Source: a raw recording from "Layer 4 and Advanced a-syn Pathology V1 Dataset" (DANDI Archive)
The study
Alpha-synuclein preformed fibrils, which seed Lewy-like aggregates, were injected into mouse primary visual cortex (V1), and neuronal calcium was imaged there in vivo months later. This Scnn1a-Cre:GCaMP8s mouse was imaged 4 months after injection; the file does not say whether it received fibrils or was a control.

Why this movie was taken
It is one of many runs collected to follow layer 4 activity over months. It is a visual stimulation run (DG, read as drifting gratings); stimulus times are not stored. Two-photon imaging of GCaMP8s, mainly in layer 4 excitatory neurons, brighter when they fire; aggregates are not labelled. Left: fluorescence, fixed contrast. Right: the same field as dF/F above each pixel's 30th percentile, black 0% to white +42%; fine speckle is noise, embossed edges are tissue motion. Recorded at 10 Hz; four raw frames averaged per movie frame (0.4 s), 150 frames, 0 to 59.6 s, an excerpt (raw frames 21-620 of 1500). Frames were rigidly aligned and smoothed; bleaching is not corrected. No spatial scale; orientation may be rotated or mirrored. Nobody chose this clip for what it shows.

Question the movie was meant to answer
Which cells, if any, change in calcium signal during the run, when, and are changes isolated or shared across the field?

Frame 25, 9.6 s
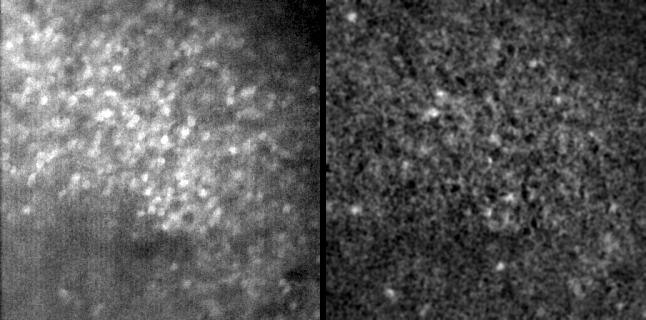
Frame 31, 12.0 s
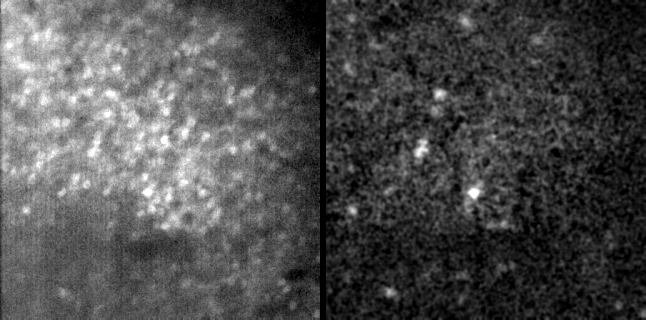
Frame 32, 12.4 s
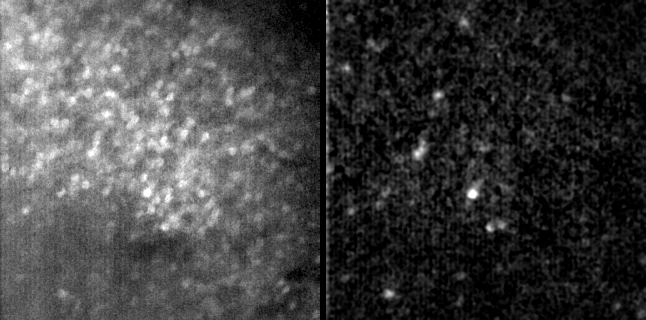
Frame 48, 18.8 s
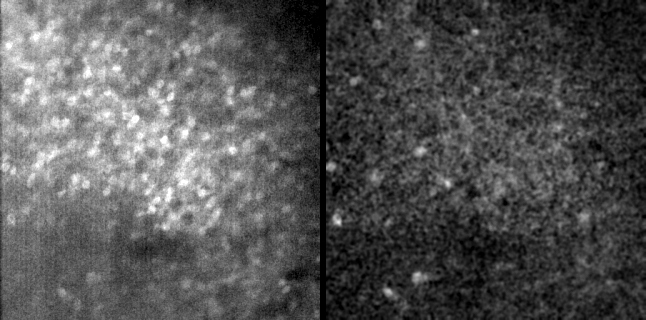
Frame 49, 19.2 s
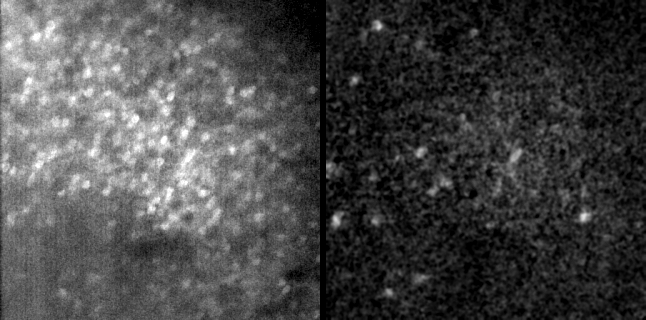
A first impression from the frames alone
Possible hidden ~16 s repeat shared by separate cells and the background. Seen: the lower-left soma is raised at about 9.6-10.0, 25.2, 42.0-42.4 and 58.0-58.4 s, and has another pair of bursts at 36.8 and 52.4 s. The left-margin lower-band soma is raised at 10.8-12.8, 27.2-27.6, 42.4-44.0 and 58.4-59.6 s. Cells of the upper-left pair stand out at 18.8-19.2, 35.2 and 49.2-50.8 s, though not always the same member. The diffuse signal falls sharply at about 12.4, 27.6, 43.2 and 59.2 s. All these spacings lie near 15-16 s, and the sites occupy different phases. The notes record the reactivations but not a common interval. Inference: a repeating grating sequence with cells tuned to different steps would give this, and so would a slow arousal or movement rhythm. Against it: there are at most four cycles, the period was picked by eye from selected frames, the same cells also fire at other times (the lower-band soma at 1.6-4, 6.8 and 48.4 s; the upper-left group at 31.2 s), and several expected events are missing.

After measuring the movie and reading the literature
Sixteen-second repeat may be the grating schedule
The suspected 16-second rhythm in this mouse visual cortex movie is weak and comes mostly from a few hand-picked cells; a 4-second beat found in all six movies examined, and a weaker repeat every four or eight beats in four of them, suggest a cycled series of moving stripe patterns, but no stimulus record exists to prove it.

The claim was that separate cells and the background in this V1 layer 4 movie share a repeat near 16 s. First, what cannot be tested: there is no stimulus log, running or pupil record, and the later raw frames are not available. I used neuropil-subtracted traces from the fluorescence panel.

As a shared repeat it fails: 8% of the 99 most active cells pass at 16 s, near the 5% expected by chance (p=0.54). Some individual events are real. The lower-left soma fires at 36.8, 42.0, 52.4 and 58.0 s, two pairs each about 16 s apart, and its autocorrelation peaks at 15.6 s (p=0.024 for a chosen cell). An unnamed neighbour of the lower-band soma does better (p=0.005). The lower-band soma itself does not (p=0.39), the upper-left cells prefer 18-20 s, and the background does not fall at 59.2 s or repeat significantly (p=0.21). Motion does not explain the falls.

A faster beat is clearer. Cells have a spectral peak near 4 s in six of six movies, above shuffled data in five, with a phase that agrees across runs cut at different points (R=0.84, p=0.008), though this movie is about 1 s off. A 4-s grating trial would give this; I infer it. The dimmest tissue is modulated too, so screen light leak may contribute.

Comparing population responses between 4-s trials, similarity is highest eight trials apart, raised at three to five, and lowest at one or two. An eight-step contrast is significant here (p=0.007) and in four of five others. But in a scan of periods, four or eight trials is best in only four of six movies, and in neither movie of mouse 1420, whose two sessions of one field also share no order. The contrast was chosen after seeing the profile, and an earlier test did not raise the 16-s lag. A cycled grating series is therefore favoured at about 60%, over chance at about 30%.

Processing: averaging four raw frames gives 0.4 s samples and cannot make a 4- or 16-s period, but a 60-s excerpt holds under four 16-s cycles, which makes chance repeats easy, and high-pass filtering shapes the lag profile, so nulls were filtered alike. The 30th-percentile display exaggerates the start, where baseline is high.

The record gives no timing and no source paper was found. Grating-driven layer 4 responses are ordinary: nearest opened is PMC6971207, with other timing and random order. Nothing here bears on synuclein pathology.

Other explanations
1. Coincidence from hand-picked times in sparsely active cells, on top of a 4-s trial in random or changing order (about 30%). For: 8% of active ROIs pass at 16 s, two upper-left cells and the field mean do not repeat, 59.2 s is not a fall; no shared order across sessions. Against: the eight-step contrast in five of six movies.
2. Slow arousal, movement or vascular rhythm near 16 s (about 7%). For: broad baseline changes shared by some cells and the field mean. Against: field-mean p=0.21; the population pattern survives removal of the frame-by-frame field median. No running or pupil record.
3. Artefact (about 3% for the 16-s events). Against: normal image match at the falls, left-panel traces. For the 4-s beat a light leak from the stimulus screen or field-wide brightness change is not excluded: the dimmest 5% of the field is also modulated at 4 s, 1.9% of its mean here vs 1.3% for cells, and by 0.7-13.9 raw units vs 2.2-29.5 for cells across movies. Cells always move more in raw units, so an equal added leak alone does not explain them, but that dim area is tissue with out-of-focus signal, so it is not a clean control. Either reading still points to the stimulus or run clock.
4. Pathology-related rhythm (under 2%): nothing in the file tests it; the injection is unknown.

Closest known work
Nearest: PMC6971207 (opened at passages): V1 layer 4 calcium imaging in Scnn1a-Cre mice, eight drifting directions, 3 s grating plus 5 s grey, pseudo-random within blocks. Same: cell type, area, grating-driven calcium signal. Differs: timing, random order, endoscope, no fibrils. Left as new: only the inferred 4-s timing of this dataset, which is bookkeeping rather than biology.
PMC7092962 (opened at passages): mouse V1 two-photon, drifting gratings; around 90% of layer 4 cells respond. Differs: 6.5 s grating, 13 s blank, no fibrils, no sequence analysis.
PMC8643497 (opened at passages): two-photon imaging 9 months after striatal fibril injection, somatosensory cortex layer 2/3, hyperreactivity. Differs: area, stimulus, no periodicity.
PMC6448874 (search abstract only; not opened): orientation tuning to drifting gratings in V1.

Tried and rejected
- A common 16-s repeat across active cells: rejected (p=0.54). Sensitivity: an injected 16-s repeat was recovered by the trial-lag test only when strong (amplitude 3) and in 20% of ROIs (p=0.003), and missed in 5-10% of ROIs, so a small subset is not ruled out.
- Windowed trial-vector test: lag 8 significant in the three mouse 1001 movies (p=0.001-0.022), lag 4 in none of six. Whole-waveform versions raised lag 4. The result depends on the test.
- Simple trial permutation replaced by surrogates shuffled before filtering, since filtering depresses short lags.
- Field-mean 4-s peak as a marker: unreliable; in the 2-6 s band it falls at 2.04 s in rec_16238724 and 4.72 s in rec_16238715.
- 4 s is not the tallest 2-12 s cell peak in rec_16238715 and rec_16239221.
- Matching cells between the mouse 1001 movies: fields did not register (peak 0.15-0.20).
- First extraction failed on a library argument, rerun.

